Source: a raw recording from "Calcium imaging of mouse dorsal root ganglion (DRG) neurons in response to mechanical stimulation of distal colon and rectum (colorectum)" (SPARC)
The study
Raw recordings of sensory neurons in T12 to S1 ganglia kept connected to the mouse colorectum ex vivo, during distension, mucosal shear (20-30 ml/min) and, per the record, chemical stimuli, to find which neurons respond and in which ganglia.

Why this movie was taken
It is one of many routine recordings, not chosen for its content. It shows an L1 ganglion of a female mouse, 16.7 weeks, saline group. VGLUT2 neurons express GCaMP6f (brighter when calcium rises); only a small share serve the colon. The stimulus, read from the file name, is fluid flow along the colorectal lining; onset times are not recorded. Widefield. Top: fluorescence as deposited, reduced in size. Bottom: same field, aligned, each spot's rise over baseline relative to its surroundings (black none, white 4%), lightly smoothed. The bottom panel hides whole-field changes; focus shifts, movement or debris can light it up, and rings or crescents are probably dust on the optics. 175 frames, 0 to 34.8 s, one kept in 12 of 2100, so brief events can be missed. Scale unknown; the record's pixel size and frame rate do not fit this file.

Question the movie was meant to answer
Does fluorescence change in any cells of this ganglion during the recording, and if so where and when?

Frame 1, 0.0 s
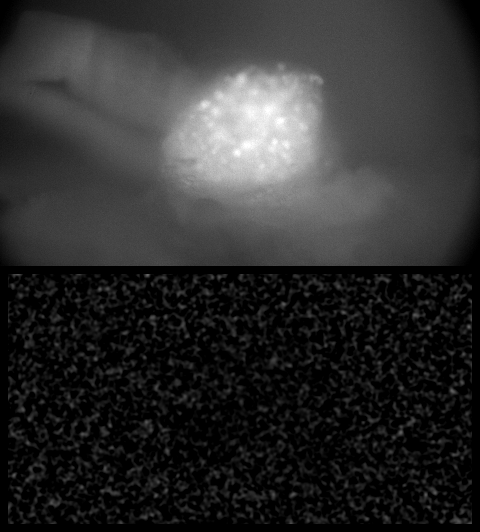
The L1 dorsal root ganglion houses the cell bodies of sensory neurons. Each has one axon that splits, one branch running to a peripheral target and the other to the spinal cord. A few serve the colorectum, where flow along the lining can deform their endings and open mechanically gated channels. If the depolarisation reaches threshold, spikes travel up the axon. When they invade the soma, voltage-gated calcium channels open and calcium binds GCaMP6f, so the cell body brightens within a fraction of a second and dims more slowly as calcium is pumped out. The experiment asks whether any VGLUT2 neuron here reports mucosal shear this way; most serve other tissues and should ignore it.

At the start, the ganglion appears to be at rest. Dozens of rounded somata stand out from a diffuse glow, probably from out-of-focus neurons deeper down, while the attached pale trunks, probably nerve or root, are much dimmer. The brightest somata need not be firing, because steady brightness also depends on GCaMP6f expression, depth and resting calcium. The relative-change map shows only fine grain, on and off the ganglion alike, with no soma-sized rise. Whether flow has begun is unknown.

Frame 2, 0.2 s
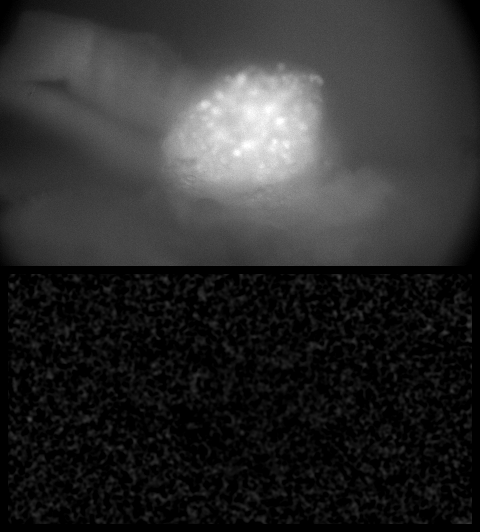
The ganglion stays quiet: no VGLUT2 soma shows a calcium rise over these 0.2 s. The same neurons keep the same relative brightness, and the relative-change map holds only fine grain that rearranges between frames. That grain has faded slightly across the whole field, over the nerve trunks and empty bath as much as over the ganglion, so it is noise rather than neurons calming down.

GCaMP6f is fast enough that a burst of spikes invading a soma would probably have begun to brighten it within this interval. A lone spike could still go unseen, since it admits little calcium and the glow from deeper cells dilutes the signal. Silence is the expected resting state for most of these neurons, because many sensory neurons fire little without a stimulus. It cannot yet tell us whether flow has not started or whether these cells simply do not sense it.

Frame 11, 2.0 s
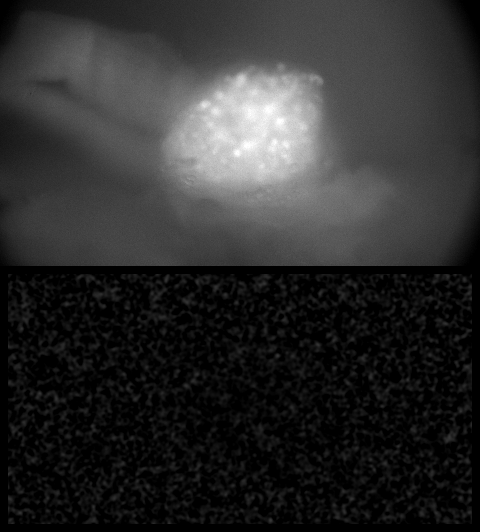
The VGLUT2 neurons remain quiet through 2.0 s: no soma brightens and stays bright from one frame to the next. The faint specks in the relative-change map come and go within a frame and are no stronger over the ganglion than over the nerve trunks or bath, so I would not count any as a calcium transient.

This longer silence says more than the first 0.2 s did. A neuron firing a sustained train would keep admitting calcium faster than it could clear it, so its soma should have stayed visibly raised over several frames. Travel time is unlikely to be hiding a response, since even slow unmyelinated axons, at roughly half a metre to a metre per second in other work, would cover a few centimetres in under a tenth of a second. Probably flow has not begun, or no colorectal afferent in view is being driven to repetitive firing. Isolated spikes remain possible.

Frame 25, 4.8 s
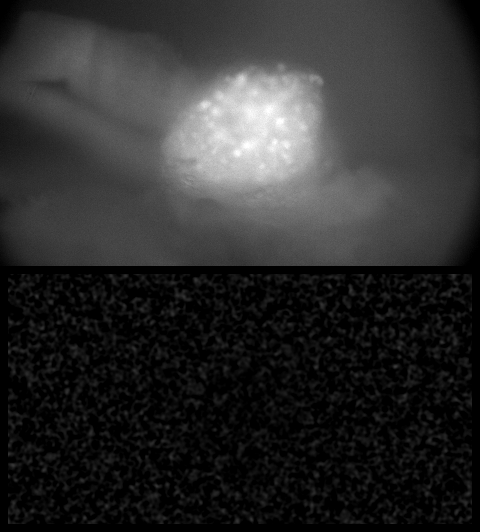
The VGLUT2 neurons still show no convincing calcium response by 4.8 s; the somata keep their relative brightness and none holds a rise. The one candidate is a small spot near the ganglion's edge, on the side facing the paired trunks. It lifts at about 3.4 s, peaks near 3.8 s at roughly 1 to 2% over its surroundings, and is gone by 4.4 s, staying in one place throughout.

A brief burst in a small neuron could give so short a transient: in a similar preparation, GCaMP6f followed single spikes up to 4 Hz (PMC6513768), so little calcium signal need outlast the last spike. The spot is, however, smaller than most somata in view and lies at the tip of a dark streak on the ganglion, where a trapped particle could change the light instead. Weaker specks also appear over the bath at 3.8 s and over the trunk at 4.4 s, where there are no somata. I would not count it unless the same spot brightens again. Either flow has not begun, or no neuron in view is firing steadily to it.

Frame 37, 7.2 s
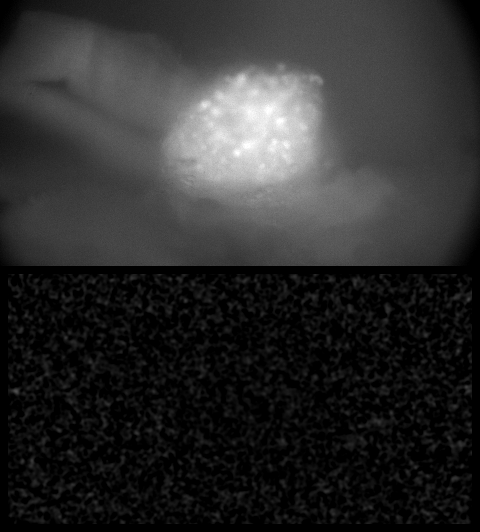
The VGLUT2 neurons stay at rest through 7.2 s: no soma brightens beyond the frame-to-frame grain. The edge spot from 3.8 s has not brightened again, which weakens the case that it was a neuron beginning to fire. A faint patch appears at 7.2 s, but it lies along the margin of the pale tissue beside the ganglion, outside the cluster of somata. A slight shift of that tissue, or noise, explains it better than calcium entry.

The grain is, if anything, finer over the ganglion than over the bath, probably because brighter cells give proportionally less photon noise. A modest transient in a superficial soma should therefore be easier to see there, though glow from deeper neurons still dilutes it. If flow is already on, an afferent that fired only briefly at its onset and then adapted could have been missed between the retained frames; sustained firing in a visible soma is less likely.

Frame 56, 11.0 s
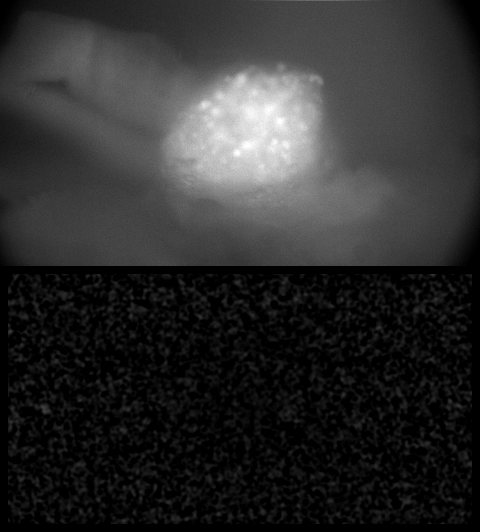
The VGLUT2 neurons remain at rest through 11.0 s, with no soma rising above the grain and staying there. The clearest speck, at 11.0 s, lies at the margin of the nerve trunk, well away from the cell bodies, and was absent at 10.4 s. It is more likely noise or a drifting particle than calcium entering a neuron.

The anatomy makes this silence unsurprising even if flow is already on. In mouse, L1 neurons reach the colorectum mainly through the lumbar splanchnic nerve. In other work, that pathway carried mostly afferents tuned to probing of the outer wall or mesentery, and only about 4% of its mechanosensitive fibres were mucosal, against about 25% in the pelvic pathway, which enters at L6 and S1 (PMC6288476). Mucosal afferents are also generally silent at rest. An L1 ganglion may therefore hold few shear-sensitive neurons, possibly none in the focal plane. The frames cannot separate that from flow not having started.

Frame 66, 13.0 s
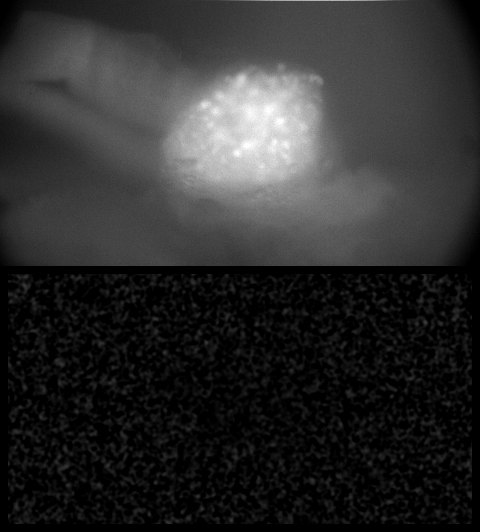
The VGLUT2 neurons stay at rest through 13.0 s, with no soma rising above the grain from one frame to the next. The speck beside the nerve trunk at 11.0 s is gone by 11.4 s, which fits noise or a particle. A faint point at 13.0 s lies near the ganglion's margin on the trunk side, but it is barely above the grain and was absent at 12.6 s, so I would not call it a calcium transient unless it persists.

The continued quiet also argues against widespread ongoing firing. In other work, injured or inflamed sensory neurons often discharge without a stimulus, and repeated bursts would probably have made some somata flicker by now. Here the neurons probably sit below threshold, giving a steady background for spotting a later response. Steady low-rate firing could still be hidden, because a constantly raised calcium level would be absorbed into the baseline.

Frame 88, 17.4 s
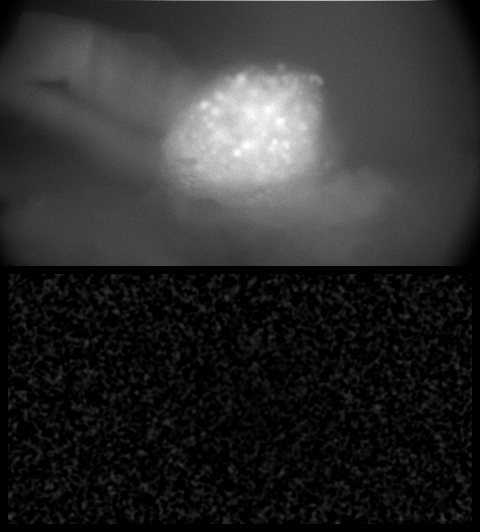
The VGLUT2 neurons stay quiet through 17.4 s, with no soma holding a rise, and the faint point seen near the trunk-side margin at 13.0 s is gone by 13.8 s, as expected of noise. The only new hint, at 17.4 s, is a weak, ragged patch near the ganglion's bath-facing margin, among the small superficial somata. It barely exceeds the grain and is not evident at 16.6 s.

If a neuron there were starting to fire, calcium entry should make a compact, soma-sized spot that strengthens or fades smoothly over the next frames. A ragged patch with no single cell standing out fits noise better, or a slight tilt or focus shift of the ganglion, since small movements change brightness most where bright somata border dark bath. I would not count it as a response yet. The neurons otherwise remain at a stable resting level halfway through the recording.

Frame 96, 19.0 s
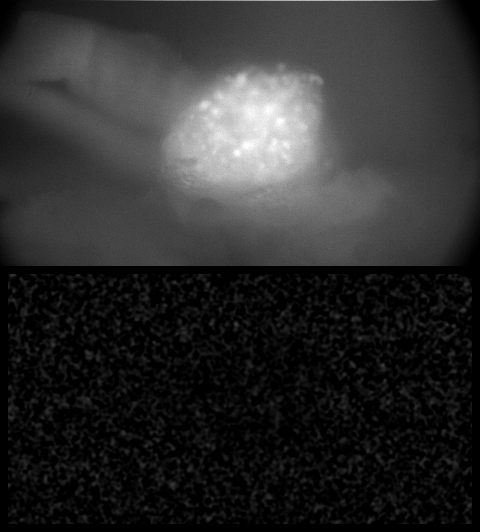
The VGLUT2 neurons stay at rest through 19.0 s. The weak patch near the bath-facing margin at 17.4 s did not sharpen into a single soma or leave a fading trace over the next frames, so it was most likely noise rather than the start of firing. No other cell body rises above the grain, which remains as strong over the nerve trunks and bath as over the ganglion.

The ganglion and its trunks also hold their position and focus, so there is no sign of the attached tissue being tugged, as a strong colorectal contraction might do through the nerve. That does not show whether flow is on, because gentle shear could bend mucosal endings without moving anything here. It does mean that movement is unlikely to be hiding a sizeable calcium rise in the superficial somata during this interval.

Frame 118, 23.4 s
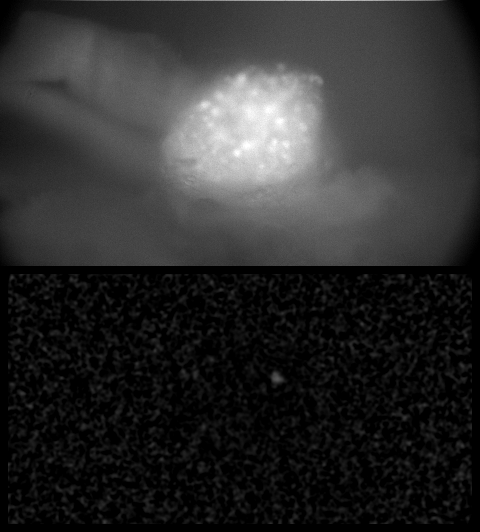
One VGLUT2 neuron in the ganglion's interior, among the bright central somata, now appears to be taking up calcium, the first convincing candidate response of the recording. Its compact, roughly soma-sized spot is absent through 22.2 s, steps up at about 22.4 s and stays in the same place through 23.4 s, while its neighbours stay within the grain. A focus shift should have changed several bright somata together, and a drifting particle would be less likely to stay put.

The rise is only about 1 to 1.4% over baseline, probably because glow from deeper neurons dilutes it; at rest this cell does not stand out from its surroundings. Having stepped up, the signal holds for about a second instead of fading. In a similar preparation GCaMP6f separated spikes arriving at up to 4 Hz (PMC6513768), so one spike should have faded by now, and the hold suggests that several are arriving.

A lone responder suits the small share of colorectal afferents in L1, and flow could be driving it. Without an onset time, spontaneous firing or input from another tissue remains possible. The small edge spot of 3.8 s also glows weakly until about 23.2 s, too faintly to interpret.

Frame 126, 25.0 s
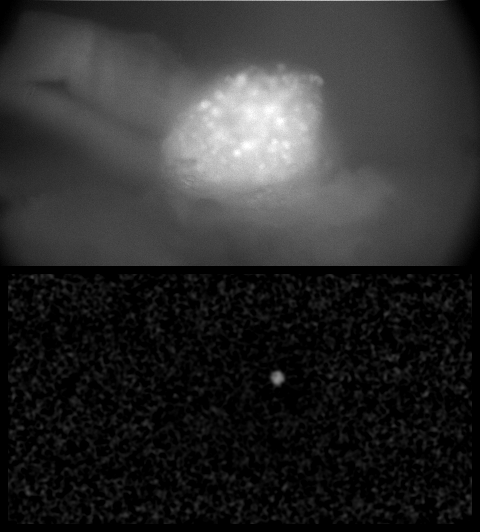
The central VGLUT2 neuron is now clearly active, so I would upgrade it from candidate to response. After holding for about a second at its first level, its calcium signal takes a second step, mostly between 23.4 and 23.6 s, reaches its top by about 24.0 s, and then holds near 2 to 2.5% over baseline through 25.0 s. The spot has filled out into a round, soma-sized disc that stays in place, as expected of calcium throughout one cell body.

The second step suggests that the neuron began to fire faster, as if its drive had strengthened. In other sensory neurons, trains of more than about 50 spikes also gave a change of slope during the rise (PMC6709205), so the way the soma handles calcium could contribute. The plateau that follows suggests that calcium entry has come to match removal by pumps, exchangers and internal stores. After one brief burst, I would expect some decline over this second, although slow clearance from a large soma could mimic a short plateau. The neuron is therefore probably firing repeatedly, with little adaptation so far.

No neighbour rises with it, so there is no visible cross-excitation between somata. The drive probably arrives along this cell's own axon, but whether flow in the colorectum causes it remains unproven.

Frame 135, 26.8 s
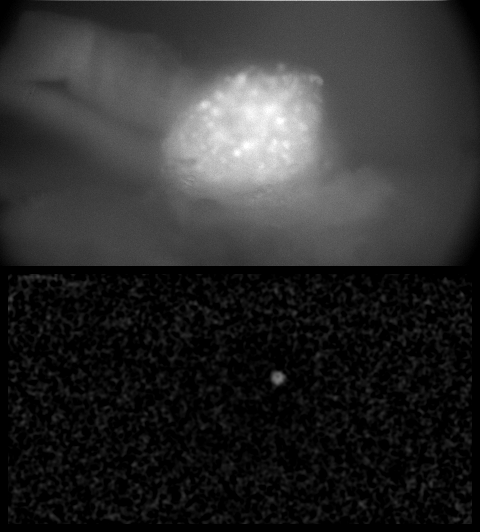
The central VGLUT2 neuron keeps its calcium raised through 26.8 s, more than four seconds after the rise began, but the signal has sagged slightly, from roughly 2.3% to just under 2% over baseline. GCaMP6f usually releases calcium within about a second of a brief burst, so so slow a decline suggests that spikes are still arriving, probably less often. The endings may be adapting, or the drive may be weakening. Slow calcium clearance from the soma, including release back from mitochondria, could also stretch the tail after firing has stopped; in other sensory neurons, trains of more than about 50 spikes left a plateau during the decay (PMC6709205).

The disc now has a slightly dimmer centre. That could be the nucleus, from which GCaMP6f is largely excluded, but the dip is close to the grain.

No other soma clearly joins in. The small spot at the ganglion's trunk-side edge, seen at 3.8 s, brightens again at 26.2 and 26.4 s and is gone by 26.8 s. Return to the same place makes random noise or a passing particle unlikely. It could be a small neuron firing in brief bursts, but it is smaller than most somata and sits at the tip of a dark streak, so something fixed to the surface remains possible. I would keep it as an unresolved second candidate.

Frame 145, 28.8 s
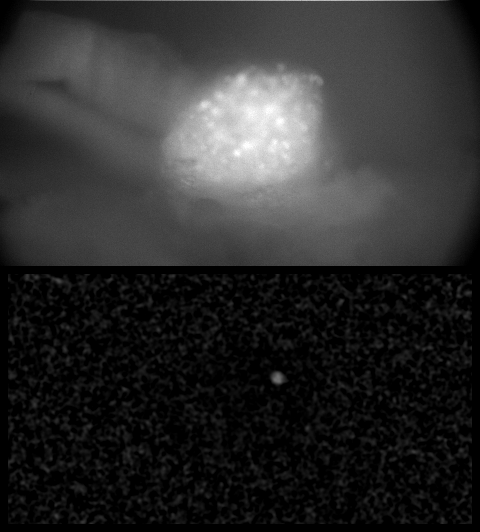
The central VGLUT2 neuron is still holding raised calcium about six seconds after its rise began, and the level keeps easing down, from just under 2% to roughly 1.7% over baseline between 26.8 and 28.8 s. The sag is gradual, with no second climb, so no large new burst appears to have reached the soma. Firing that thins out as the endings adapt would give this slope. So would calcium left by an earlier train leaving slowly, because a big, rounded soma has little membrane for pumping relative to its volume and mitochondria can release stored calcium for many seconds. A sharper fall later would suggest that spikes had been sustaining the level until then.

The dimmer centre at 26.8 s did not persist, so it was probably grain rather than the nucleus. No neighbouring soma has joined, so the response remains confined to one cell, and its link to colorectal flow is still unproven.

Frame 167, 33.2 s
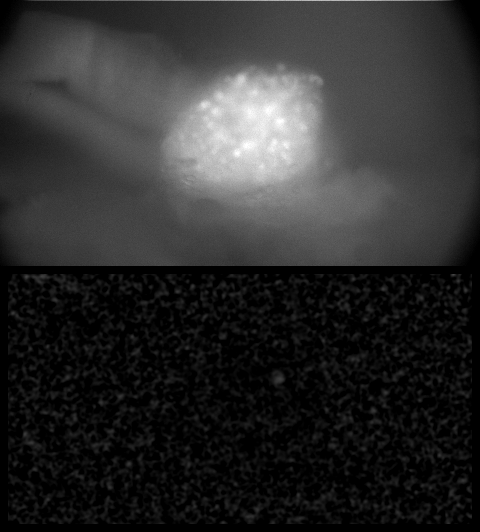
The central VGLUT2 neuron is now returning toward rest: its calcium signal falls from about 1.7% to roughly 0.8% over baseline between 28.8 and 33.2 s, with most of the loss after about 31 s. The weak spot that remains stays in the same place, so this is calcium leaving one soma rather than the cell drifting away.

There is no abrupt drop to mark the end of a spike train. Yet after about 31 s the signal falls roughly twice as fast as it had since the peak, whereas simple clearance after firing had stopped should slow as calcium falls. Spikes that thin out and then nearly cease would fit. So would mitochondria holding up a plateau by releasing stored calcium until they run low, as described in cultured sensory neurons. The shape of the fall alone cannot separate them.

No other soma has clearly responded. Whether the decline reflects adaptation, the end of flow or an unrelated burst remains unknown.

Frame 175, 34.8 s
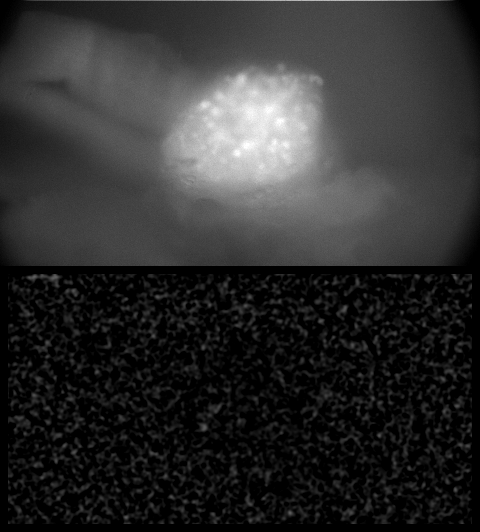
The central VGLUT2 neuron is still recovering when the recording ends. Its signal is clear at 33.4 s and falls to a faint trace from 33.8 s; averaged over the last second, about a quarter of the peak rise remains. The last frame is noisier across the whole field and hides the trace there. Pumps, exchangers and internal stores have probably cleared most of the calcium, with little firing left to replace it.

In the last frame, the small trunk-side edge spot of 3.8 and 26.2 s brightens once more. The recording ends before its course can be seen. The same spot also flickers in the three other recordings of this ganglion that I compared, so it is not chance noise, but a small neuron and something fixed to the surface remain possible.

The recording therefore gives one convincing responder, active from about 22.4 s with a two-step rise, a plateau and a slow fall, still unfinished after roughly 12 s. The same cell showed no rise in a recording from this layer during probable distension. That would suit a mucosal afferent, which answers shear but not distension (PMC6513768), although such fibres usually give only a brief burst when the mucosa is stroked (PMC6288476). Without flow timing or a repeat trial, spontaneous activity remains possible. Other neurons may have fired too weakly, too briefly or too deep to see.

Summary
Sensory neurons in this L1 ganglion receive spikes along axons from peripheral tissues, a few from the colorectum. Spikes that invade a soma open voltage-gated calcium channels, and calcium binding brightens GCaMP6f. From 0 to 22.2 s the VGLUT2 neurons showed no convincing calcium rise; most brief specks did not persist, and similar ones appeared over bath and nerve trunk. At 22.4 s one central soma began to take up calcium. Its signal stepped to about 1 to 1.4% over baseline, held for a second, stepped again to about 2 to 2.5% by 24.0 s, held through 25.0 s, eased to just under 2% at 26.8 s and about 1.7% at 28.8 s, then fell faster to about 0.8% at 33.2 s. About a quarter of the rise remained when the recording ended. Repeated spikes, probably faster after the second step, built and maintained the plateau, with pumps, exchangers and internal stores then clearing the calcium. Its neighbours stayed within noise. Flow along the colorectal lining may have driven this cell, but its timing is unknown.

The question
Yes: fluorescence changes convincingly in one neuron, in the ganglion's interior among the bright central somata. The rise is absent at 22.2 s, visible at 22.4 s, strongest around 24 to 25 s, still clear at 33.4 s and not fully gone at 34.8 s. Its compact, fixed shape and time course fit calcium in one soma better than debris or a focus shift. There is no ganglion-wide rise: overall brightness only drifts down by under 1%. A small spot at the trunk-side edge brightens near 3.8, 26.2 and 34.8 s, and weakly near 23 s; it flickers in the three other recordings of this ganglion that were compared, and is unresolved between a small neuron and something fixed to the surface. Brief, weak or deep changes could be missed. The movie cannot show that flow caused the response.

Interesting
1. The neuron's calcium rises in two steps, stays raised for about 12 s and falls about twice as fast after about 31 s. A drive that strengthens, thins and nearly stops could do this. So could the soma's own calcium handling, including mitochondria releasing stored calcium: in other sensory neurons, long spike trains alone gave a change of slope in the rise or a plateau in the decay (PMC6709205). Confidence is high for the long response, moderate for the steps and the faster fall, low for the cause. Recording spikes from its axon during imaging, with and without blocking mitochondrial calcium uptake, would separate them.

2. No neighbouring soma visibly joins in, although other work describes coupling between sensory neurons and through satellite glia, increased after colonic inflammation (PMC4602093). Coupling may be weak here, or too small to see; confidence is moderate. Driving one soma while imaging its neighbours, before and after inflammation, would test it.

3. The neuron starts after at least 22 s of apparent silence, and showed no rise in a recording of the same layer during probable distension. It could be a mucosal afferent, which answers shear but not distension (PMC6513768), an input from another tissue or a spontaneous burst; I cannot choose. Repeated flow with logged onsets, plus retrograde tracer from the colorectum, would decide.

